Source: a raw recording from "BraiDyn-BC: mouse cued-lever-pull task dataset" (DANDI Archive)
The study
25 mice were imaged over 15 sessions while water-restricted and head-fixed, learning to pull a lever with the right forelimb within 1 s of a tone and hold it for water. The collection was made to relate cortex-wide activity to movement and to behavioural change during learning.

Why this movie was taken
It is one excerpt among many, not chosen for its content. Awake female VGluT1-Cre::Ai162 mouse VG1-GC#119, 154 days old, training day 2. GCaMP6s in excitatory neurons reports population calcium, not single cells, through intact skull. Olfactory bulbs top, visual cortex bottom, left hemisphere left. Left panel: blue-excited fluorescence, fixed contrast. Right: blue minus violet dF/F against each pixel's 25th percentile in the clip, -5.7% (black) to +24.8% (white); some vessel signal remains. Nine raw frames averaged per frame, 0.3 s apart, 0-59.4 s; no spatial scale. Tones (0.2 s): 3.9 and 16.0 s (missed), 43.6 s (successful pull); water 43.8 s. Pull bouts: 6.0-9.1, 11.2-12.3, 17.5, 20.3-27.4, 29.5-30.1, 33.4-34.6, 38.1-39.6, 43.8-47.8, 50.3-51.1, 53.8-54.7, 58.3-59.0 s. Lick contacts occur near these, also 16.6-17.1 s. The averaging blurs brief events.

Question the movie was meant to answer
How, if at all, does activity across dorsal cortex vary in place and time with tones, pulls, licking, water and body movement?

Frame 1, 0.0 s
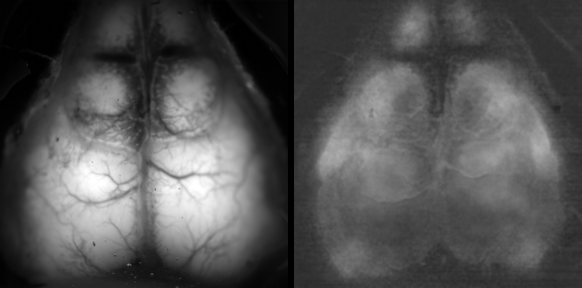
Excitatory neurons across both hemispheres of an awake mouse's dorsal cortex are being read out together. GCaMP6s brightens when spiking and synaptic input raise calcium, and each pixel pools many cell bodies and neurites through the skull. The olfactory bulbs lie in front, followed by frontal and motor cortex, then somatosensory cortex with retrosplenial cortex along the midline, and visual cortex at the back. These areas are coupled through thalamic loops, long-range cortical axons and the callosum, so homologous regions often rise together. GCaMP6s decays over hundreds of milliseconds, so each frame also carries recent activity. The experiment asks whether tones, right-forelimb pulls, licking and water engage particular areas or the whole sheet; on training day 2, the tone probably has little learned meaning.

No tone or pull has occurred yet in this clip, but the cortex is not silent. Calcium is moderately above the low baseline in the bulbs, anterolateral frontal cortex and central somatosensory cortex, and highest along the lateral margins, probably near face and mouth representations. Medial posterior cortex is quieter, with small raised patches at both posterolateral edges. The roughly bilateral pattern suggests ongoing spontaneous or movement-related activity, though what drives it cannot be told from one frame. Vessel-shaped lines reflect residual blood signal rather than neurons.

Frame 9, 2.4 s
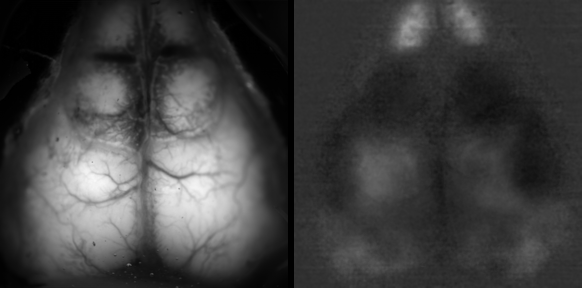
Excitatory activity leaves the front of the cortex first, while the olfactory bulbs surge and then fall back. From 0.3 to 1.5 s, calcium falls through frontal-motor cortex and the lateral face-mouth margins. By 2.4 s both are at or below their 25th-percentile reference, most deeply in the right hemisphere. Central somatosensory cortex outlasts them: its right patch is strong by 0.3 s, its left patch stays high from 0.9 to 1.5 s, and both then fade. The small posterolateral patches weaken less. This staggered decline argues against one uniform dimming of the sheet.

No tone, pull or lick is recorded here, but the load sensor averages about twice its session mean over 0-2 s and only a tenth of it over 2-4 s. The decline therefore coincides with the mouse settling after a body movement, and touch or posture feedback may explain why limb areas are among the last to fade. GCaMP6s decay smooths the decline, and residual blood signal may deepen the dip. The bulbs peak around 1.2 s and the left has lost about half of that by 2.4 s. They climb while frontal cortex falls, so sniffing or odour probably drives their mitral and tufted cells independently of motor cortex.

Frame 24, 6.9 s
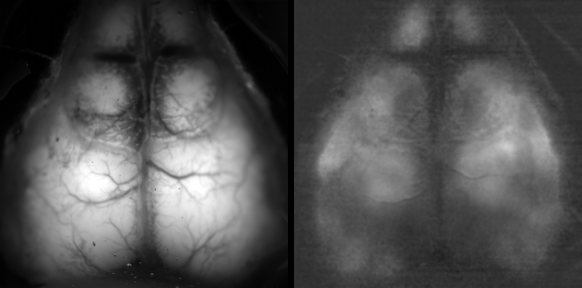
Excitatory cortex goes from near rest to broad, bilateral activation as the mouse starts pulling and licking. The bulbs drop sharply by 3.0 s, and somatosensory activity fades. The missed tone at 3.9 s brings no clear cortex-wide response. Both posterolateral patches, probably visual cortex, are already climbing before it and crest near 4.2 s; the left then falls to reference by 5.1 s while the right stays raised.

A weak rise in right lateral somatosensory cortex at 4.8-5.4 s precedes the recorded pull while body movement is low, so it perhaps reflects a small whisker or face movement. At 6.0 s, as pulling and lick contacts start, the midline sinus and its tributary veins flash while cortex rises only modestly. The brain shows almost no sideways shift then, so a brief venous blood change from body effort is likelier than displacement, though up-down movement is not excluded.

By 6.9 s, frontolateral, limb somatosensory and face-mouth areas are strongly active, the bulbs have partly recovered, and medial posterior cortex lags. Right somatosensory cortex is at least as active as left, though a right-forelimb command should favour the left. Lick contacts at 6.0-6.6 s and body movement about three times the session average make licking, whole-body movement, arousal and sensory feedback likely contributors.

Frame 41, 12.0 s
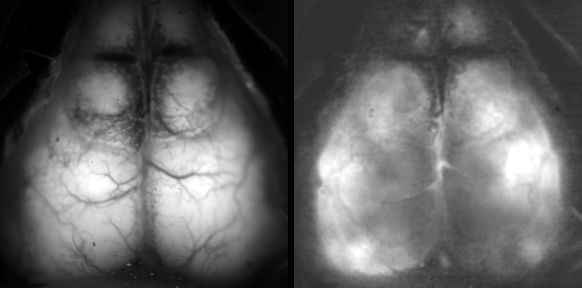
Excitatory activity moves from limb to lateral face-whisker cortex, so pulling does not produce one fixed map. During the first bout, at 7.8-8.7 s, frontal and lateral face-mouth activity has fallen away now that lick contacts have stopped, while paired central patches, probably limb somatosensory cortex, stay raised near 11%. This fits continuing limb contact or posture feedback.

As that bout ends, visual cortex brightens at 9.0 s, and by 9.3 s calcium rises across most of the cortex, most strongly in left posterior cortex. Body movement over 8-10 s is more than three times the session average, so whole-body movement with arousal probably drives it. By 10.2 s, before the next pull or lick, right lateral somatosensory cortex is already building, and it is intense by 10.8 s. By 12.0 s, after lick contacts at 11.3-12.0 s, left lateral and both frontal areas have joined while left limb cortex is comparatively low. Whisking or other facial movement may start this pattern, and licking probably adds to it.

The two bulbs part company: the right falls to reference by 10.5 s while the left stays near 15%, then the left collapses by 11.4 s as the right partly returns. Unequal nostril airflow could explain this. The sinus waxes and wanes from 8.7 s, so residual blood signal adds to the map.

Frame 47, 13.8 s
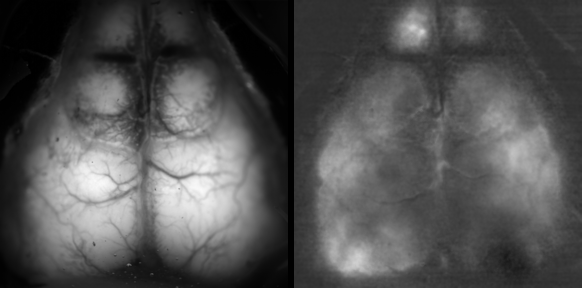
Excitatory cortex winds down in stages as the pull bout ends, with visual areas outlasting the pull and the licking. At 12.3-12.6 s the paired central limb patches rise briefly as right lateral face-whisker cortex falls from its peak, which fits sensory feedback from releasing the lever or shifting posture; body movement over 12-14 s is still twice the session average. Frontal cortex then falls further, while lateral cortex is still clearly raised at 13.8 s.

Left posterolateral, probably visual, cortex is brightest at 12.3-12.6 s, where it reaches the top of the display, so its true peak is unknown. It stays high until 13.5 s and drops by about a third at 13.8 s. Its right counterpart reaches less than half that level, and neighbouring cortex falls below reference by 13.8 s. Such asymmetry argues against arousal alone; unequal visual input or local suppression is possible, though residual blood signal could deepen the dip. The left bulb keeps strengthening as the right fades late, so the bulbs again do not act as one unit; unequal nostril airflow could contribute.

The sinus brightens and dims within 0.3-0.6 s without a matching sideways shift of the brain, so a rapid venous blood change, or movement toward or away from the camera, is likelier than sideways displacement.

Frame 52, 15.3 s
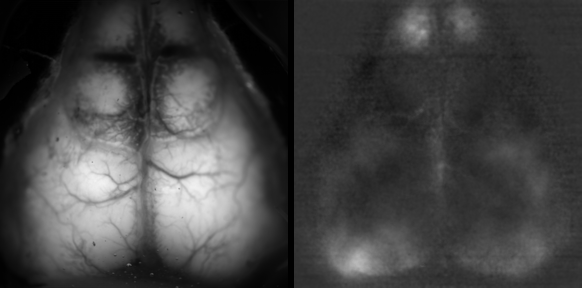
Lateral face-whisker cortex rallies briefly before going quiet, so the wind-down I described at 13.8 s was uneven. At 14.1-14.4 s lateral calcium rises by a few percent, more strongly on the right, while frontal cortex only holds its level and the limb areas keep fading. No pull, tone or lick is reported here and body movement is below the session average, so whisking or another small facial movement is likelier than a whole-body one. By 15.3 s most of this activity has gone and frontal cortex is at or below reference. GCaMP6s in cortical neurons takes roughly 0.4-0.65 s to lose half its signal (PMC4177405), so losing all of it within 0.6 s suggests that spiking dropped abruptly and that blood inflow probably deepened the fall.

Posterior, probably visual, cortex follows a different course. Its right-sided dip is deepest at 14.1 s and nearly gone by 14.7 s, perhaps brief local suppression, though blood signal remains possible. The left patch weakens until 14.7 s, then both sides rise as lateral cortex quiets. The left bulb fades while the right barely changes, so their difference narrows.

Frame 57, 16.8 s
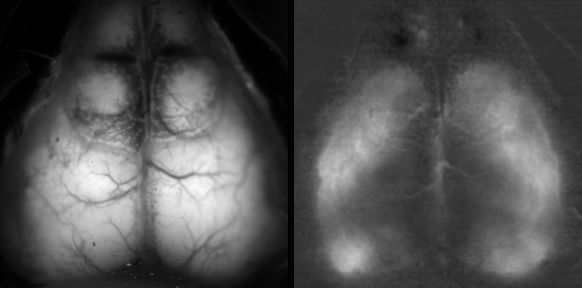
Frontal and lateral face-mouth cortex switch from quiet to strong bilateral activity just after the 16.0 s tone, as the mouse starts licking. Both lateral areas are at or near their lowest at 15.6-15.9 s. Frontal cortex lifts faintly at 16.2 s, a frontolateral band emerges at 16.5 s, and by 16.8 s that band is intense on both sides while central limb and medial posterior cortex stay low. Lick contacts begin at 16.6 s and the next pull only at 17.5 s, so tongue and jaw commands with mouth feedback probably dominate. In other mice a tongue-jaw motor area lies in lateral frontal cortex and is needed for contralateral licking (PMC6859494). The tone may have prompted the licking, but one pairing cannot show this, and the 3.9 s tone brought no such response.

Both visual areas strengthen before the tone, so it did not start their rise, and they weaken as frontolateral cortex rises. A sinus flash accompanies the start of licking at 16.5 s. The bulbs collapse between 16.5 and 16.8 s, faster than GCaMP6s decay readily allows. The brain shifts very little sideways, so residual blood signal probably adds to any pause in sniffing.

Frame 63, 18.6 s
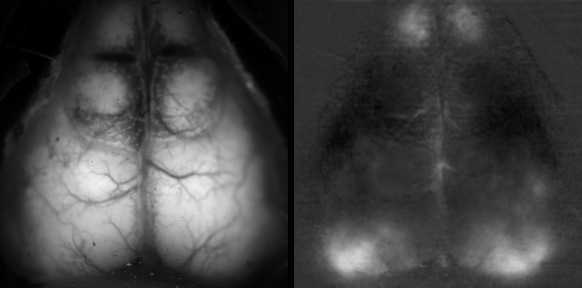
Licking-related activity in frontal and face-mouth cortex peaks and collapses, while visual cortex again outlasts the movement. Both frontolateral areas and both face-mouth areas peak at 17.1 s, as lick contacts end, at similar strength on the two sides. By 17.7 s, around the brief pull at 17.5 s, they have partly faded and the paired central limb areas have risen, leaving a more even map. This fits a handover from tongue and jaw to limb and posture signals, but there is still no clear left-sided bias for the right forelimb.

Frontolateral cortex falls steeply after 17.4 s and is below reference by 18.6 s. Spiking probably stopped, and blood inflow after the activity may deepen the dip. Both visual areas peak together at 17.7-18.0 s, the left higher, and look nearly equal by 18.6 s because the left falls faster; arousal or visual input could raise them together.

Both bulbs recover between 17.1 and 17.7 s, probably as sniffing resumes after licking.

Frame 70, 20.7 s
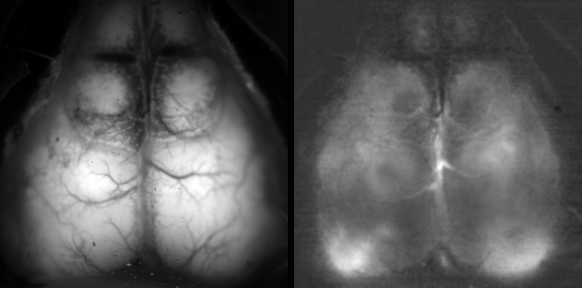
Excitatory cortex settles after licking, then activates broadly as the longest pull bout so far begins at 20.3 s with a short burst of licking. During the pause, frontal cortex climbs back toward reference by about 19.5-20.1 s, the right side last, while lateral face-mouth cortex is lowest at 18.9-19.2 s and recovers over about a second. Limb areas also sit below reference. This slow recovery fits suppressed firing or blood inflow after the intense activity. The bulbs fade steadily to 20.1 s, perhaps with weaker sniffing. Visual cortex weakens more gently, and the right side begins to rise again just before the pull.

No clear frontal or limb build-up precedes the pull at this time resolution. At 20.4 s both hemispheres rise almost evenly as the sinus and tributary veins flash, much as at 6.0 s, with no matching sideways shift, so a venous blood change probably contributes. By 20.7 s the map has neural-looking structure: both visual areas are highest, right central-lateral somatosensory cortex is next, and left limb cortex rises less. Body movement has jumped to more than twice the session average, so the right-sided limb weighting points to posture, whole-body movement and sensory feedback beyond a right-forelimb command.

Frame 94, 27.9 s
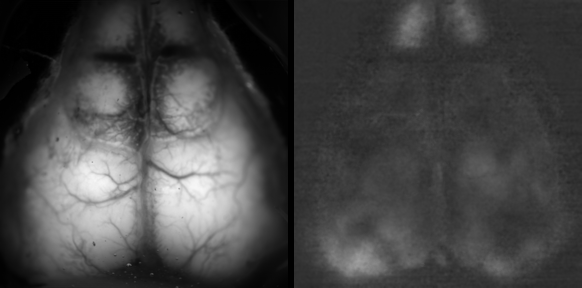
Limb somatosensory cortex stays active through most of the long pull, while frontal cortex takes part only at its start, when the mouse also licks. Lick contacts end at 20.7 s, and frontolateral calcium declines from then to about 2% at 21.9 s and nearer reference by 22.8 s. The sinus flash fades, leaving paired central patches that average 11-12% to 27.0 s. Because GCaMP6s would decay well within those seconds, ongoing input must be sustaining them, probably touch and muscle feedback from holding the lever and moving the body, which exceeds the session average throughout. Frontolateral activity therefore probably reflects licking or pull onset more than the hold.

Both patches strengthen from 24.6 s and peak at 25.5 s with a weaker rise across much of the cortex, perhaps a fresh effort or posture shift. The left patch is then broader and slightly brighter, a modest hint of right-forelimb weighting. Both then fade for about two seconds while the lever is still being pulled, and by 27.9 s, half a second after release, the left is nearly gone and the right faint. Body movement declines over the same period, so this activity may follow effort or movement rather than pulling itself.

Visual cortex is strong until 24.6 s, then weakens before release, while the bulbs, recovered by 21.9 s, stay raised until then, so both follow other drives.

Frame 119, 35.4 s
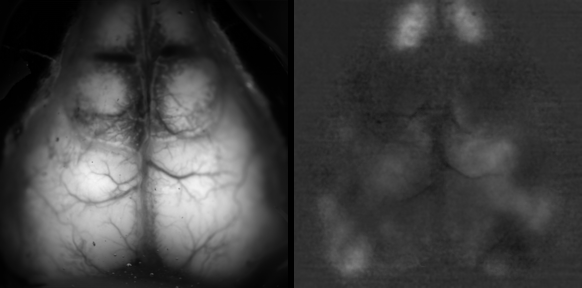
Two short pulls, each with lick contacts at its start, recruit much the same cortical network, the most repeatable pull-related map so far. At 30.3 s, just after the first, and at 34.2 s, during the second, calcium is high in both limb somatosensory areas, frontolateral and face-mouth cortex, and visual cortex, especially on the left, while a medial frontal patch on each side stays lower. Body movement stays below the session average, so large whole-body movement is not needed for this map. Limb action and its feedback, licking and arousal probably drive it. The left limb area is larger and brighter first, but the two are nearly equal at 34.2 s, so the right-forelimb weighting hinted at earlier does not hold consistently.

Between pulls, frontolateral cortex falls below reference by 31.8 s and most of the cortex by 33.0 s, suggesting reduced firing, perhaps deepened by blood inflow. In the second pull frontal activity declines once licking stops at 33.9 s, while limb activity holds until release at 34.6 s and is still visible at 35.4 s, more strongly on the right, consistent with posture or touch feedback. Vessels now appear dark, so residual blood signal still contributes. The bulbs dip while the cortex is quiet at 33.0 s, then strengthen as the cortex fades, again following a separate drive.

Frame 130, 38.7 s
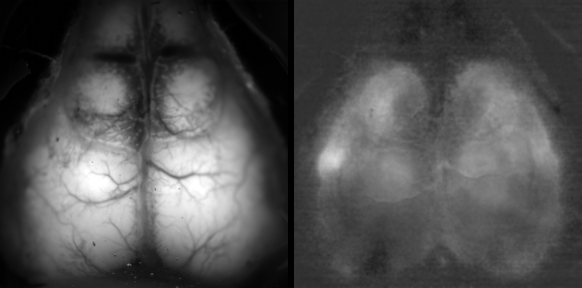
Excitatory cortex falls into its deepest quiet period so far, then reactivates from the midline outward into a new pull. By 36.0 s limb activity has gone and right visual cortex is already far below reference. By 36.6 s lateral and posterior cortex on both sides have followed, down to the floor of the display, while frontal cortex dips less. A widespread drop in firing after movement is likely, with delayed blood inflow probably deepening it. The bulbs lose their signal by 36.0 s and are lowest around 37.2-37.8 s, when cortex is already recovering.

At 37.5 s, before the 38.1 s pull, medial posterior cortex, probably retrosplenial with adjoining visual cortex, rises to about 6% together with a strip beside the midline and, less, right visual cortex, while lateral somatosensory cortex stays suppressed. There is no tone or lick, and body movement over 36-38 s is only a tenth of the session average, so gross movement is an unlikely cause. Arousal or preparation for a self-initiated pull is possible. Veins flash at pull onset without a matching sideways shift, again favouring a blood change. By 38.7 s frontolateral, limb and face-mouth areas have joined, most strongly left face-mouth cortex, as lick contacts occur from 38.1 to 38.7 s, so licking probably accompanies the forelimb action in this map.

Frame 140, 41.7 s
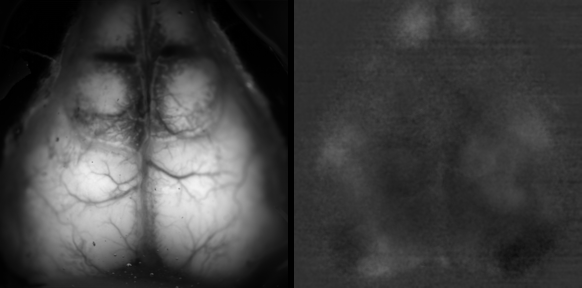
Limb somatosensory cortex again outlasts frontal cortex as the pull ends, before most of the sheet quiets. Frontolateral calcium is already falling at 39.3 s, after lick contacts stop at 38.7 s, and by 40.2 s, about 0.6 s after release, frontal cortex is near reference and the left face-mouth peak has gone. Both limb areas stay raised until 41.1 s, more strongly on the right, where activity extends posterolaterally, perhaps into trunk or parietal cortex. The right area loses less than half its signal in the 1.5 s after release, which outlasts simple GCaMP6s decay, so posture or touch input probably continues.

By 41.7 s the left limb area has gone and the right is faint, while weak lateral face-whisker activity remains. Right visual cortex sinks steadily below reference as a small left posterior patch rises late; local suppression or blood inflow could explain the dip. The bulbs rebound by 39.3 s, peak around 39.6-40.2 s and then weaken, perhaps with sniffing. The sinus, dark at 39.3-39.6 s, largely returns to baseline after release, consistent with a blood change during effort.

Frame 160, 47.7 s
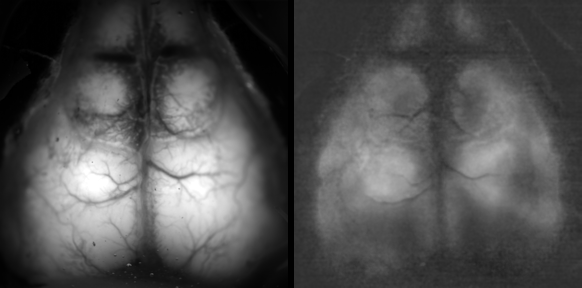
Frontolateral and face-mouth cortex lead the rewarded pull and, unlike in the long unrewarded pull at 20.3 s, stay active throughout it. The sequence starts from deep quiet: by 42.9 s, before the tone, both limb areas and both visual areas are far below reference and the bulbs are sinking, probably from reduced firing plus blood inflow. At 43.8 s frontolateral cortex is up on both sides while limb areas only approach reference. Tone, pull and water fall within 0.2 s, so their contributions cannot be separated.

By 44.7 s limb areas have joined near 11%; they dip slightly and then strengthen to about 15% at 47.1 s, probably through touch and posture feedback. Lick contacts last from 43.8 to 47.4 s, whereas in the earlier long pull they ended within 0.4 s and frontolateral activity lapsed. Licking for water is therefore the likeliest reason the face-mouth and frontal areas stay active, while the medial frontal patches again stay lower. Visual cortex remains low until 47.7 s, when activity spreads along the lateral margins, so the wider sheet joins only seconds after the water.

The bulbs are lowest at 43.2-43.5 s, just before the pull, and recover late, perhaps as sniffing resumes. Veins turn from bright to dark during the pull, so residual blood signal still contributes.

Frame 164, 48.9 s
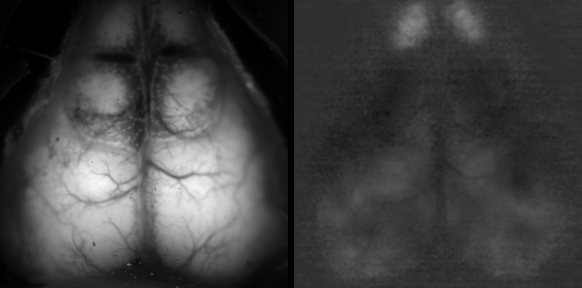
Excitatory cortex shuts down from front to back as the rewarded pull ends, while the bulbs switch on. At 48.0 s, just after release, activity has spread into both visual areas, so most of the sheet is briefly active. Frontolateral and face-mouth cortex then fall steeply and are below reference by 48.9 s. Lick contacts stopped at 47.4 s, and a drop this fast is at the quick end of GCaMP6s decay, so motor and licking-related drive probably stopped abruptly, with blood inflow perhaps deepening the dip.

Both limb areas start higher and reach reference later, as do a thin medial frontal strip beside the midline and a band running posterolaterally toward trunk or parietal cortex. The limb areas halve in about half a second, close to ordinary GCaMP6s decay, so they need no continuing input after release. Visual cortex keeps a weak signal, again outlasting frontal activity.

The bulbs climb from 47.7 s, peak around 48.6 s and are still raised as the cortex quiets. This repeats their recovery after the 16.6 s licking and fits resumed sniffing, though breathing was not measured here.

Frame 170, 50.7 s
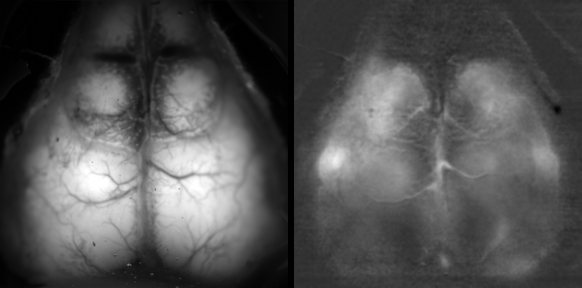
Frontal and face-mouth cortex sink below reference after the rewarded pull, recover, then fire strongly with the next pull and its licking. Both are lowest at 49.5 s, but frontal cortex is near reference by 49.8 s, well before the 50.3 s pull, while left lateral cortex lags. Blood inflow may deepen the trough, but so quick a frontal rebound suggests that resumed firing also contributes.

Right visual cortex does the opposite, brightening from 49.2 s, peaking around 49.8 s and weakening as the pull begins. With the left almost silent, a one-sided visual or local drive is likelier than arousal. The bulbs fade by 49.8 s and stay low, perhaps as sniffing subsides.

At 50.4 s the veins flash again as effort begins; the brain starts to shift slightly sideways only afterward, so a blood change is likelier than displacement. By 50.7 s frontolateral cortex is strong on both sides, limb areas rise less, and a compact lateral patch, probably face or mouth cortex, is brightest on the left. Lick contacts from 50.3 to 51.0 s span this rise, so tongue and jaw activity probably contributes along with the forelimb action.

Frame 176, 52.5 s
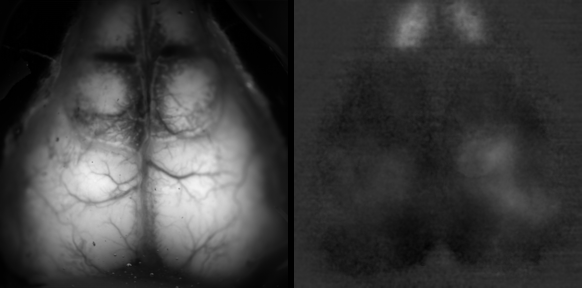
The pull-related network shuts down from front to back again, leaving right limb cortex active longest. Frontolateral and face-mouth areas peak at 51.0 s, as lick contacts end and just before release at 51.1 s. They fade through 51.9 s, and frontal cortex is below reference by 52.5 s, so motor and licking drive has probably ended, with blood inflow perhaps deepening the dip.

As the front fades, right limb cortex and a band running posterolaterally, perhaps trunk or parietal cortex, become clearest at 51.6-52.2 s and persist at 52.5 s, when left limb cortex is barely visible. The same right-sided tail followed the pull ending at 39.6 s. Right cortex mainly receives touch and muscle input from the left body, so settling posture or left-limb contact is likelier than right-forelimb feedback.

The bulbs reappear faintly at 51.3 s, within 0.3 s of the last lick and before frontal cortex quiets, and are strong by 51.9 s. They keep strengthening after the vein flash has gone, so resumed sniffing fits better than a blood or movement artefact.

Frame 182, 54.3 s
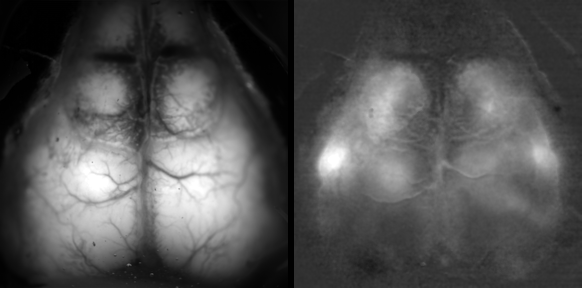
The cortex repeats the quiet-then-pull cycle of 49.5-50.7 s. The right limb and posterolateral tail is gone by 53.1 s, leaving only a small left limb patch slightly above its surroundings, as frontal and lateral cortex sink well below reference. Right lateral cortex is lowest at 53.4 s. Reduced firing plus delayed blood inflow probably deepens this trough. The bulbs fade over the same period, perhaps with weaker sniffing.

Right visual cortex again brightens alone, from 53.1 to 53.7 s, more weakly than before, then fades as the pull proceeds. This repetition makes chance less likely but does not identify the drive.

Around the onset of pulling and licking at 53.8 s, the left anterolateral frontal edge is the first frontal region to rise. By 54.0 s both frontolateral areas and both compact face-mouth patches are active while veins flash, again suggesting a blood change with effort. The flash subsides by 54.3 s as these areas strengthen, which supports a neural contribution. Left face-mouth cortex is strongest, and lick contacts at 53.8-54.3 s make tongue and jaw activity a likely source. Left limb cortex now exceeds right, fitting right-forelimb use, though that bias has been inconsistent.

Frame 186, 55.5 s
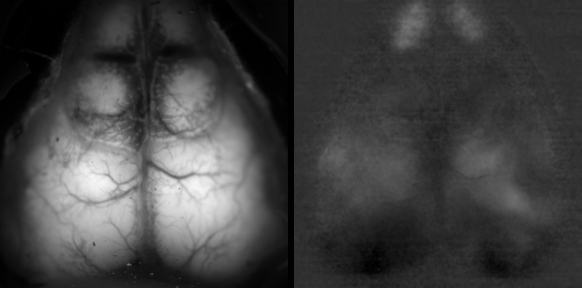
The pull network shuts down from front to back for a third time, again leaving right limb cortex and its posterolateral band active longest. Face-mouth and frontolateral calcium declines from 54.3 s, when lick contacts end and before release at 54.7 s, and frontal cortex is near reference by 55.5 s, so the front appears to follow licking more closely than the end of the pull. The right band, perhaps trunk or parietal cortex, is clear by 54.6 s, so it starts during the pull and is not purely a settling response. Body movement over 54-56 s is above the session average, so posture or left-limb feedback during bracing could produce it. The left limb bias at 54.3 s has reversed by 55.5 s.

Both visual areas sink below reference by 55.5 s, unlike their rise after the rewarded pull, so posterior activation is not a fixed consequence of release. Reduced firing or blood inflow could explain the dip.

The bulbs reappear at 54.6 s as the vein flash disappears, but strengthen until 55.2 s. This continued rise after the last lick favours a neural contribution, probably resumed sniffing.

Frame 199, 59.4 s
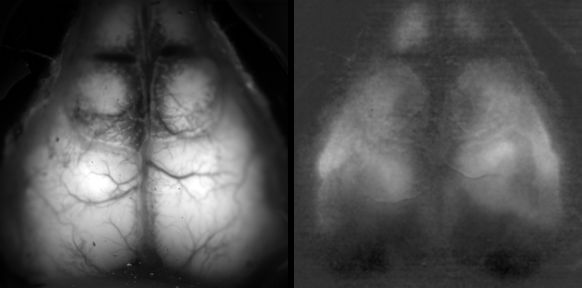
The cortex quiets, then launches another self-initiated pull through the same network. Both limb areas and the right posterolateral band fade by 56.7 s, with a right lateral trough that probably combines reduced firing and blood inflow. The bulbs fall below reference by 56.4 s and lower still by 57.3 s.

At 58.2 s, as lick contacts begin and just before the 58.3 s pull, the left anterolateral frontal edge again leads as the veins flash. It may carry jaw or forelimb drive, though averaging cannot separate preparation from onset. By 58.8 s both face-mouth areas are strongest, frontolateral cortex is high and limb areas have joined. At 59.4 s, after licking and pulling end at 59.0 s, the front and face-mouth areas decline while right limb cortex holds its peak and the bulbs return, as in earlier cycles.

Left visual cortex rises slightly at 57.0-57.3 s, then both visual areas sit below reference during the pull. Right visual cortex does not brighten alone beforehand, so that earlier pattern is not required. Across the clip, licking best accompanies frontolateral activity, and pulling with body movement best accompanies limb activity; tones predict little, and water's effect remains inseparable from pulling and licking.

